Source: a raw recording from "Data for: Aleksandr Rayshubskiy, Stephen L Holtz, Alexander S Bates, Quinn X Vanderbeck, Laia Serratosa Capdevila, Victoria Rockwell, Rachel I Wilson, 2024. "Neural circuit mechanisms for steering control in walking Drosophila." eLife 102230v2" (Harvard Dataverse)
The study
The authors examine neural circuits for steering in walking Drosophila. This deposit holds 177 two-photon trials of the central complex from four experimental and four control flies. File labels suggest GCaMP6f in E-PG compass neurons, with pump puffs (presumably ATP) meant to activate P-EN1 neurons through the channel P2X2; all of this is inferred.

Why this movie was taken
It is one control trial, inferred to carry P2X2 without the P-EN1 driver, for comparison with experimental flies. The fly is alive, inferred to be tethered on a ball; walking is not shown. Top: green is channel 1 (inferred GCaMP6f, brighter when calcium rises), magenta the red detector (source unknown). Bottom: green dF/F of the same field, black-red-yellow-white for 0 to 1.0, relative to each pixel's 20th percentile. 250 frames, 0.2420 s each, 0 to 60.5 s. Inferred puffs at 1.3, 8.7, 15.5, 22.7, 29.4, 36.7, 43.1, 50.0 and 56.3 s; substance, dose and site unrecorded. Each frame averages 3 volumes of 16 planes, so depths overlap. Smoothed, no motion correction: movement can change dF/F, and mottling in dim recordings is mostly noise. Neuropil, orientation and scale are unknown.

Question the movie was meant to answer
Does the green signal change during the trial, where and when, and is any change related to the puff times?

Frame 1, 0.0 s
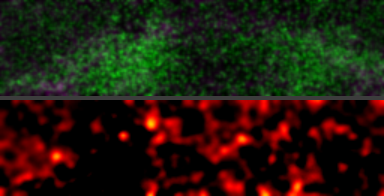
The neurons filmed here are probably E-PG compass cells of the fly's central complex, reporting their calcium through GCaMP6f. In other work, each E-PG cell links a wedge of the ring-shaped ellipsoid body to a glomerulus of the protocerebral bridge and to the gall, and population activity in the ring forms a single bump that moves around it as the fly turns; P-EN cells carry turn signals from the bridge back to a neighbouring sector, shifting the bump (PMC5440168). Puffed ATP would open P2X2 channels, letting in cations and depolarising P-EN1 cells; this fly should lack the driver, so its puffs test for effects of pressure, leak expression or ATP itself.

At this moment, before the first puff, the neurons sit at resting activity. GCaMP fills two broad, diffuse territories separated by a dimmer gap. These are most likely the two flanks of the ellipsoid body seen obliquely, with the lower part of the ring outside the field, because sibling recordings show one arch or ring in this position. One flank is brighter, yet its dF/F is almost dark, so its brightness reflects indicator content or steady calcium near its own low baseline, not a transient. The scattered dF/F spots lie mostly over dim tissue, where photon noise inflates the ratio, so I cannot identify a bump.

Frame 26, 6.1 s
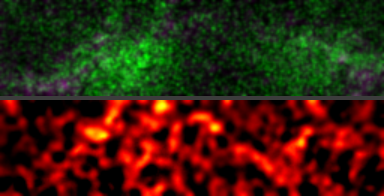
The neurons of the brighter flank leave the low level of the first second and then fluctuate weakly, with no lasting response to the first inferred puff. A rise of about 0.2 in GCaMP dF/F appears on the side facing the gap at 1.9 s, about 0.6 s after the puff. It forms a connected patch over well-labelled tissue, but it is lost by 2.4 s and an equally large rise follows at 2.9 to 3.2 s before the signal fades by 3.9 s.

If the 1.9 s rise is real, it could be E-PG activity shifting as the fly turned, or a response to pressure, ATP or leaky P2X2; one puff cannot separate these. Tissue movement is a strong rival, because the red-channel landmarks are also displaced at 1.9 s, and a shift would brighten one edge.

The same flank is dark around its inner part at 5.1 s and back within the mottling at 6.1 s, so changes of about this size also occur with no puff nearby. No stable bump is evident.

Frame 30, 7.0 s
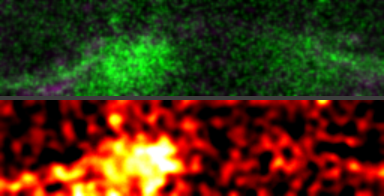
The neurons of the brighter flank now raise their calcium strongly without a puff: the rise comes more than 5 s after the first inferred puff and 1.7 s before the next. GCaMP dF/F builds from the mottled level at 6.1 s, starting in the lower part at 6.3 s, spreading by 6.6 s, pausing at 6.8 s, and peaking near 0.7 at 7.0 s on the gap-facing side.

The red landmarks shift by about 2% of the field height at the onset and then stay roughly in place while the signal keeps growing across the flank, so displacement within the plane does not produce the rise and calcium probably does. A brain shift at the start of the bout may mean that the fly itself began to move. The thin lateral strand, probably the E-PG tract toward the gall, also brightens.

This rise is over three times the one at 1.9 s and has no puff to explain it. Activity confined to one flank of the ellipsoid body is what a single heading bump predicts; in other work the bump spans roughly 100 degrees of the ring (PMC5440168), and the other flank shows no matching rise.

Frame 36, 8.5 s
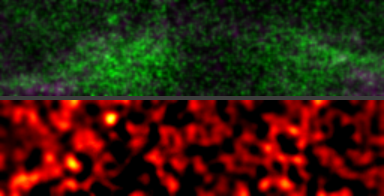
The neurons of the brighter flank return to their low baseline, ending the unprompted episode just before the second inferred puff. The gap-facing part falls most steeply, by 7.5 s, while the lower lateral part is still near its peak; both then fade through 8.0 s and are close to mottling by 8.3 to 8.5 s. A decay of about a second fits neurons ceasing to fire while calcium is cleared and GCaMP6f releases it.

The balance shifts slightly outward as the signal fades, but one small difference does not establish a moving bump. In other work, the bump sometimes fades when a fly stands still for long and returns at the same place when it moves again (PMC5306390), so fading in place would not be unusual; the bump could also leave for the part of the ring outside the field.

The red landmarks return toward their earlier position as the episode ends, between 7.5 and 8.0 s, so the brain shift and the calcium bout roughly share a time course. The small return within the plane cannot account for so broad a loss. The next puff therefore arrives on a quiet baseline.

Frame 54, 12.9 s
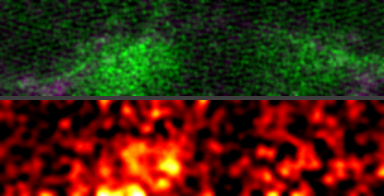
The neurons of the brighter flank give no clear, prompt response to the second inferred puff, but fluctuate and then rise strongly about 4 s after it. At 9.2 s, 0.5 s after the puff, GCaMP dF/F shows only a narrow streak over well-labelled tissue, and at 10.0 s a small patch, both barely above the mottling. This weakens the puff explanation of the 1.9 s rise, though a weak response could hide here.

The signal spreads modestly by 10.7 to 11.9 s, falls to mottling at 12.1 s, then climbs by 12.9 s across the gap-facing and lower parts. That pattern resembles the unprompted 7.0 s episode, so these neurons probably have recurring bouts of activity, perhaps as the fly moves or its heading bump returns to these wedges. The other flank again shows no matching rise.

The red landmarks shift at 12.6 s, just as the rise begins, as they did before 7.0 s. This again couples brain movement to the start of a bout without showing that movement creates the signal. Fine rippling at 12.9 s also covers tissue-free background, so it is interference in the recording rather than displaced tissue.

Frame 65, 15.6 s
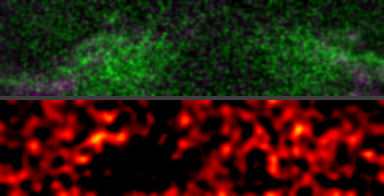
The neurons of the brighter flank prolong and then end the episode that began before 12.9 s, and most of its decline comes before the third inferred puff. Their GCaMP signal peaks at 13.4 s, strongest on the gap-facing side, and stays raised with fluctuations through 14.6 s. Lasting well beyond a second, it probably reflects repeated or sustained firing rather than one brief calcium transient.

By 14.8 to 15.1 s the gap-facing part has quietened while the lower lateral part stays raised, near 0.3; by 15.6 s nearly the whole flank is below its baseline. E-PG activity moving outward through neighbouring wedges would produce that order, and it repeats the weaker outward bias of the previous decline. The red landmarks are back near their usual position at 15.6 s, so displacement within the plane does not explain the dip. A depth change or calcium falling below its usual floor could.

The puff at 15.5 s cannot have started this decline, and 15.6 s is too early to judge any response. The other flank still shows only mottling.

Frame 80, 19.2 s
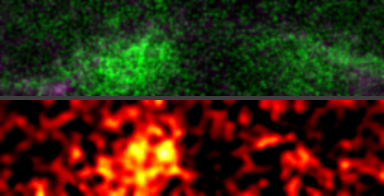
The neurons of the brighter flank show a modest rise just after the third inferred puff, fall quiet, then begin another strong episode nearly 4 s after it. At 16.0 s, 0.5 s after the puff, GCaMP dF/F rises in broken patches to about 0.2; it weakens through 16.8 s and is gone by 18.0 s. The timing resembles the 1.9 s rise, so a small puff effect is possible, but this one follows an unusually deep dip and is no larger than fluctuations seen away from puffs.

By 19.2 s the signal is strong and connected across the gap-facing and lower parts, after only mottling at 18.5 s. Strong episodes have now come about 6 s apart. With puffs about 7 s apart, three intervals cannot distinguish an internal or behavioural rhythm from a delayed effect of the puffs.

The lateral strand is sharp at 18.5 s without a rise, and indistinct at 19.2 s with one, so its sharpening does not explain the signal. The red landmarks jump again at 19.2 s, as at earlier onsets, which suggests that the fly moves when a bout begins. The other flank again lacks a matching rise.

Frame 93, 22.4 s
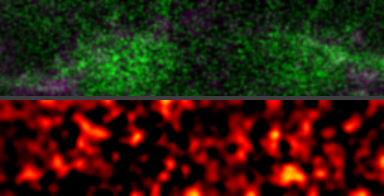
The neurons of the brighter flank sustain a strong episode that spreads outward from the gap-facing wedges, then fall silent just before the fourth inferred puff at 22.7 s. GCaMP dF/F is already near 0.7 on the gap-facing side by 19.7 to 19.9 s while the lower lateral part stays near 0.3; that part doubles only by 20.4 to 20.7 s, so the whole flank is active for the next second. Correcting for movement within the plane leaves this order, so it is probably E-PG activity extending across neighbouring wedges, as when a heading bump shifts or widens.

Two strands rising from the flank follow the same order: the inner one is bright by 19.9 s and the outer one by 20.4 s. They are probably E-PG neurite bundles running toward the bridge, each carrying the calcium of the part it serves.

By 21.9 s the flank and the inner strand have dropped to mottling together. This near-complete loss within 0.5 s is faster than the earlier one-second decay, so a depth change may add to calcium clearance, although the landmarks move little in the plane. The strong peaks fall roughly 5 to 6 s after each puff, so a delayed link remains possible. The other flank shows no comparable rise.

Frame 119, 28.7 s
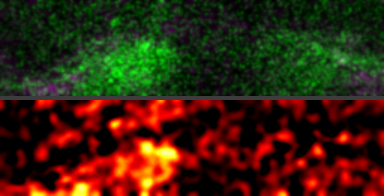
The neurons of the brighter flank stay near baseline for most of the time after the fourth inferred puff, then begin another strong episode before the fifth. At 23.3 s, 0.6 s after the puff, GCaMP dF/F is dark over the gap-facing part, so this puff gives no sign of the early rise seen at 1.9 and 16.0 s. A brief rise to about 0.2 at 23.8 to 24.1 s is within the size of the unprompted fluctuations, and only scattered spots remain by 24.5 and 26.5 s. That again weakens a prompt effect of pressure, ATP or leaky P2X2.

By 28.7 s, after a quiet 27.7 s, the signal is strong on the gap-facing side and extends through the lower lateral part. The onset comes 5 to 6 s after the puff and roughly 9 s after the previous one, so the episodes are not regularly spaced. One strong episode per puff interval still leaves a loose delayed link possible, though spontaneous or behaviour-related activity fits as well. The red landmarks shift sharply at 28.4 s, when the calcium signal has barely risen, so brain movement accompanies or slightly precedes this bout. The other flank remains mottled.

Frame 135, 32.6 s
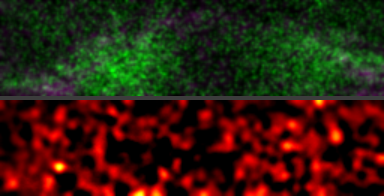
The neurons of the brighter flank reach the peak of this episode as the fifth inferred puff arrives at 29.4 s, then return to baseline from the gap-facing side outward. GCaMP dF/F averages about 0.8 there at 29.4 s, but the rise was already under way at 28.7 s, so this puff did not start it. The lower lateral part reaches its own maximum at 29.6 s and is slightly the stronger by 30.1 s, again as if E-PG activity moved toward the outer wedges. The signal falls to a weak residue by 30.6 s that fades by 31.3 s, and only mottling with a brief gap-facing flicker at 32.1 s follows. The puff could have hastened the decline, but earlier episodes ended without one.

The lateral strand stays sharp at 29.9 and 30.6 s while the flank dims, so falling calcium probably explains this decay better than lost focus. The inner ascending strand brightens with the gap-facing part at 29.2 to 29.6 s, and the outer one from 29.9 to 30.6 s, when activity has shifted outward; this supports calcium in neurites of different wedges.

This peak came 6.7 s after the fourth puff, outside the earlier 5 to 6 s range, which weakens a fixed delayed link. The other flank shows no matching rise.

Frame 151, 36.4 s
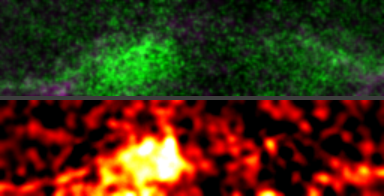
The neurons of the brighter flank stay near baseline for most of this interval, then fire strongly just before the sixth inferred puff at 36.7 s. GCaMP dF/F shows only a faint patch at 33.8 s and mottling at 35.7 s, yet by 36.4 s it saturates across the gap-facing and central parts. This rise comes about 7 s after the fifth puff and ahead of the next, so neither provides a prompt trigger. Recurrent internal or behaviour-related activity remains likelier, although a loose, late effect of the puffs cannot be excluded.

From 34.3 to 34.7 s, the flank drops below baseline with a rim of dF/F along its upper edge, repeating the 15.6 s pattern. The landmarks move little within the plane at either dip, so a depth change or truly lower calcium is likelier than a sideways shift; this recording cannot tell which.

The landmarks do shift at 36.2 s, one frame before the strong rise, and stay displaced at 36.4 s. Weaker streaks along the lower lateral edges of both flanks fit that displacement. Such edge effects poorly explain the much stronger rise inside the brighter flank, which the other still does not share.

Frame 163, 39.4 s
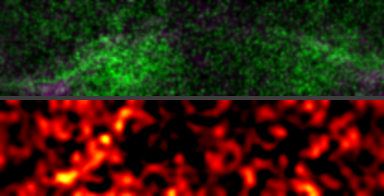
The neurons of the brighter flank carry this episode to its peak around the sixth inferred puff, then hand activity outward as it declines. GCaMP dF/F saturates across the gap-facing and central parts from 36.4 s to 37.4 s, with the gap-facing maximum at 37.2 s. The rise was already strong at 36.4 s, so the puff at 36.7 s did not start it, though it could have added to the peak.

The gap-facing part then falls from about 0.8 to 0.3 between 37.4 and 37.9 s, while the lower lateral part is still climbing to its own maximum at 37.7 s and holds near 0.4 until 38.9 s. Calcium clearance alone would dim both together, so E-PG activity probably moved across neighbouring wedges, as a heading bump does during a turn. The inner ascending strand tracks the gap-facing part, brightest at 37.2 s, and the outer strand brightens at 38.6 s, when only the lateral part remains active. This supports calcium in neurites that join each part.

This is the second decline after a puff near the peak, but earlier episodes ended without one. By 39.4 s the gap-facing part is near or below baseline with streaks along the upper lateral edge; some displacement persists then. The other flank shows no matching rise.

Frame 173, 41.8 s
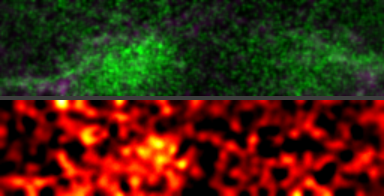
The neurons of the brighter flank stay near baseline for about two seconds, then show a weaker rise before the seventh inferred puff at 43.1 s. The gap-facing dip at 39.4 to 39.6 s fills in by 39.8 s as the rim along the upper edge breaks up, while the landmarks drift gradually back toward their usual place, so tissue returning to position may contribute. GCaMP dF/F then stays within the mottling, apart from a small gap-facing patch at 41.1 s that is lost by 41.3 s. By 41.8 s a larger, connected rise covers the gap-facing and central parts, still well below the earlier peaks.

Unlike most earlier onsets, this rise comes without the usual shift of the landmarks, so displacement within the plane explains it poorly; the other flank remains mottled. If calcium is rising, it does so 5.1 s after the sixth puff. It is still too small and too new to count as another full episode, so a loose delayed link and an internal or behavioural rhythm of similar period both stay open.

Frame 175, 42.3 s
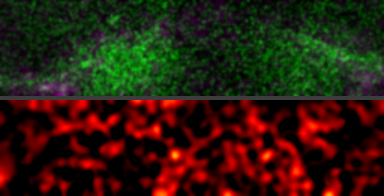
The neurons of the brighter flank briefly strengthen the rise seen at 41.8 s, then appear to lose it before the seventh inferred puff at 43.1 s. GCaMP dF/F becomes brighter and more connected at 42.0 s, about 0.4 on the gap-facing side with a patch at the lower edge, but by 42.3 s the flank is at mottling or below.

Losing almost everything in one 0.24 s frame is faster than this trial's one-second decay, and in other neurons GCaMP6f usually takes a few hundred milliseconds to fade. The landmarks move only slightly within the plane between these frames, and correcting for that does not restore the signal. A depth change may therefore exaggerate the loss, and calcium may still be raised in neurons now out of focus, but this recording cannot show it.

The rise lasted only two frames, so it is weak evidence for a full episode. The other flank still shows no clear rise above the mottling.

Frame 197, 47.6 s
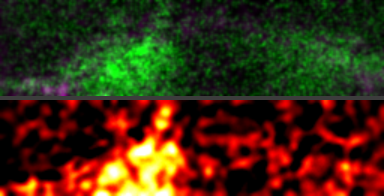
The neurons of the brighter flank stay quiet for most of this interval, then fire strongly about 4.5 s after the seventh inferred puff. A modest gap-facing patch at 43.2 s looks like a prompt response, but it is already present and more compact at 43.0 s, before the puff at 43.1 s, together with the inner ascending strand. The puff therefore did not start it. The signal stays near 0.2 until 43.7 s and is within mottling by 44.0 s.

At 44.9 s nearly the whole flank drops about 0.2 below baseline for roughly one frame, while the landmarks stay near their usual position within the plane. Lower calcium or a depth change could produce this, and neither is established. A small rise follows at 45.4 to 45.7 s.

The new episode begins at 47.4 s on the gap-facing side, as the landmarks shift again, and by 47.6 s it saturates from there to the lower edge while the inner ascending strand brightens, as expected if calcium rises in joined neurites. This comes more than 10 s after the last strong peak, so the episodes are irregular and no prompt puff trigger is evident. The other flank again shows no matching rise.

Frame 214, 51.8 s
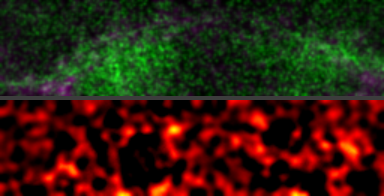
The neurons of the brighter flank sustain this episode for about another second, then quieten from the gap-facing side outward before the eighth inferred puff at 50.0 s. GCaMP dF/F is still high across the flank at 48.4 s. By 48.6 to 48.8 s the gap-facing part has fallen close to baseline, while the lower lateral part holds at 0.4 to 0.5 until 49.3 s; only a weak, diffuse rise remains at 49.6 s. The outer ascending strand stays bright with the lateral part, and the order repeats that of 15.1 and 37.9 s. E-PG activity moving into the outer wedges explains this best. The landmarks shift somewhat at 49.1 s, but only after the gap-facing part has dimmed.

A brief rise to about 0.3 on the gap-facing side at 50.1 s coincides with the puff and is gone by 50.3 to 50.5 s. It starts from an incompletely settled baseline and is no larger than rises seen without puffs, so it is not clear evidence of a response. By 51.8 s the inner part is back at mottling with a few dark spots, too small a dip to read as inhibition.

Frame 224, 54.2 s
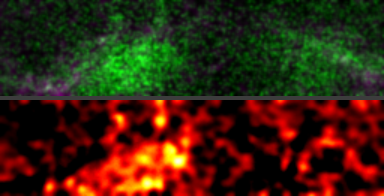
The neurons of the brighter flank first dip well below baseline, then enter another strong episode about 4 s after the eighth inferred puff and 2 s before the ninth, so neither puff triggers it promptly. GCaMP dF/F is quiet through 53.0 s and falls across the whole flank to about 0.3 below baseline at 53.2 s. It returns first along the gap-facing edge at 53.5 s, while the centre is still low, strengthens there at 53.7 s and fills the flank by 54.2 s. Activity spreading outward among neighbouring E-PG wedges would produce this order, as at 19.2 to 20.7 s, though recovery of depth after the dip could exaggerate it.

Movement and signal separate here. The landmarks shift at 52.5 to 52.7 s without any rise, and they are near their usual position at 54.2 s when the rise is strong. Displacement within the plane therefore neither creates nor is required for these bouts.

Both ascending strands brighten with the flank at 54.2 s, which fits calcium rising in joined neurites. Strong onsets have followed puffs by roughly 4 to 7 s, which is too variable for a prompt response but leaves a loose link or an internal or behavioural rhythm open. The other flank still shows no matching rise.

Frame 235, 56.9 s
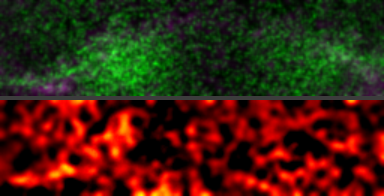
The neurons of the brighter flank carry this episode through a brief dip to a peak just before the ninth inferred puff at 56.3 s, then quieten from the gap-facing side outward. GCaMP dF/F sinks on the gap-facing side at 54.7 s while the lower lateral part stays partly raised, is widespread again by 55.2 s, and peaks near 0.55 on the gap-facing side at 55.9 s. The dip could separate two bouts of firing.

The gap-facing part is already falling at 56.1 s, before the puff, and is nearly dark at 56.4 s, in the frame that spans it. The lower lateral part and the outer ascending strand remain bright through 56.6 s, and only weak patches persist at 56.9 s. This staggered loss repeats earlier episodes and fits E-PG activity moving into the outer wedges, with each part fading over about half a second. The landmarks stay close to their usual position, so displacement by puff pressure is not supported.

Puffs near a peak have now preceded or overlapped three declines, so a suppressive effect stays possible, but this decline began before its puff and similar losses occurred without one. The other flank shows no matching rise.

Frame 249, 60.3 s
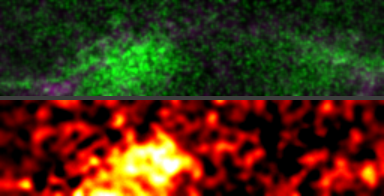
The neurons in the gap-facing part of the brighter flank stay quiet for about 3 s after the ninth inferred puff, then the flank fires strongly as the trial ends. The lower lateral part is not fully silent: GCaMP dF/F holds near 0.25 there, with the outer ascending strand bright at first, from 57.3 to 58.6 s. This could be weak E-PG activity in the outer wedges, or tissue brought into view, since the landmarks are displaced opposite to their usual direction at 57.3 to 57.6 s. It drops to baseline by 59.0 s.

A faint, broken rise at 59.8 s becomes strong by 60.0 s and saturated by 60.3 s from the gap-facing side to the lower edge. The landmarks shift as it grows, as at most earlier onsets, but so broad a rise probably includes calcium. The other flank again lacks a matching rise.

Strong onsets tend to fall in the later part of each puff interval, about 4 to 7 s after a puff, although the sixth interval held only a weak, doubtful rise. A loose delayed link, perhaps through the fly's behaviour, or suppression just after each puff remains plausible, as does an internal rhythm of similar period.

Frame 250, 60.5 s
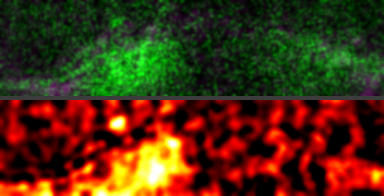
The neurons of the brighter flank keep their calcium high as the recording ends, 4.2 s after the ninth inferred puff. GCaMP dF/F stays near the top of its scale from the gap-facing side to the lower edge, only slightly below its level one frame earlier, while the red landmark spreads and loses its compact shape. Since the signal survives that change, focus alone explains it poorly, and sustained E-PG firing is likelier. The outer ascending strand and a band along the lower lateral edge brighten, probably through calcium in joined neurites, with tissue shift possible. The other flank gains only a faint lateral patch, and its changes near the gap are mottling.

Over the trial, these wedges show recurring strong episodes but no reliable prompt puff response. A single heading bump that repeatedly reappears on one flank of the ellipsoid body would look like this, but without walking data the bump cannot be tied to heading. A loose puff link and an internal or behavioural rhythm remain unresolved.

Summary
The neurons filmed are probably E-PG compass cells in the ellipsoid body, whose ring is seen obliquely and partly cropped. In other work, their activity forms one bump, about 100 degrees wide, that moves around the ring as P-EN cells relay the fly's turns (PMC5440168). This control should lack P2X2 in P-EN1 cells, so puffed ATP should not drive that pathway.

One flank of the ring was quiet at 0.0 s, then had recurring strong bouts, with peaks near 7.0, 13.4, 20.9, 29.4, 37.2, 47.6 to 48.4 and 55.9 s and another under way at the end. Weaker rises came at 1.9, 16.0 and 42.0 s. Within most bouts, the gap-facing wedges led and the lower lateral wedges outlasted them, clearest at 19.7 to 20.7, 37.2 to 38.9, 48.6 to 49.3 and 55.9 to 56.6 s. The brain shifted slightly at most onsets, but correcting for shift within the plane left the bouts intact. The dips below baseline at 15.6, 34.5, 44.9 and 53.2 s came without a matching shift in the plane; a depth change or lower calcium could cause them. The opposite flank never showed a comparable rise.

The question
The movie answers partly. GCaMP signal clearly changes, in one flank: compare 0.0 and 15.6 s with 36.4, 47.6 and 60.5 s. No reliable prompt puff effect appears: average signal in the second after a puff equals that in the second before. Several apparent links fail on timing: the bouts at 28.7 and 36.4 s and the 43.0 s patch began before a puff, and the 56.1 s decline preceded one. In one experimental fly, by contrast, all five puffs were followed within about a second by a strong rise on one flank. Controls can also show large rises just after single puffs, as another trial of this fly does once.

A looser link remains unresolved. Onsets fell about 4 to 7 s after the puffs, counting the weak 41.8 s rise. This clustering is moderate, was noticed only after the fact, and is not confirmed in the other trial. Similar bouts recur in a control trial with no puff logged, so puffs are probably not required. Missing walking data prevent a final decision.

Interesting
1. One flank is active without the other. A single bump in the ellipsoid body predicts this, and in another trial of this fly the opposite flank carries the strongest activity, so poor labelling there is not the cause. Confidence is high for the asymmetry and moderate for the bump reading. Imaging the whole ring with motion correction and ball tracking would test it.

2. Bouts reappear at the same place, usually as the brain shifts slightly. In other work, the bump can fade when a fly stands still for long and return at the same place when it walks (PMC5306390), so these may be walking bouts. Confidence is moderate for the coupling and low for walking; at 52.5 s a shift came without a bout, and at 54.2 s a bout came without a shift. Ball tracking and randomised puff times would separate these.

3. The inner ascending strand follows the gap-facing part (29.4, 37.2 s) and the outer one follows the lower lateral part (30.1, 38.6 s), even after allowing for movement in the plane. This suggests E-PG neurites of neighbouring wedges carrying activity outward in turn. Confidence is moderate, because depths overlap. Single-cell labelling with a calcium-insensitive reference would test it.

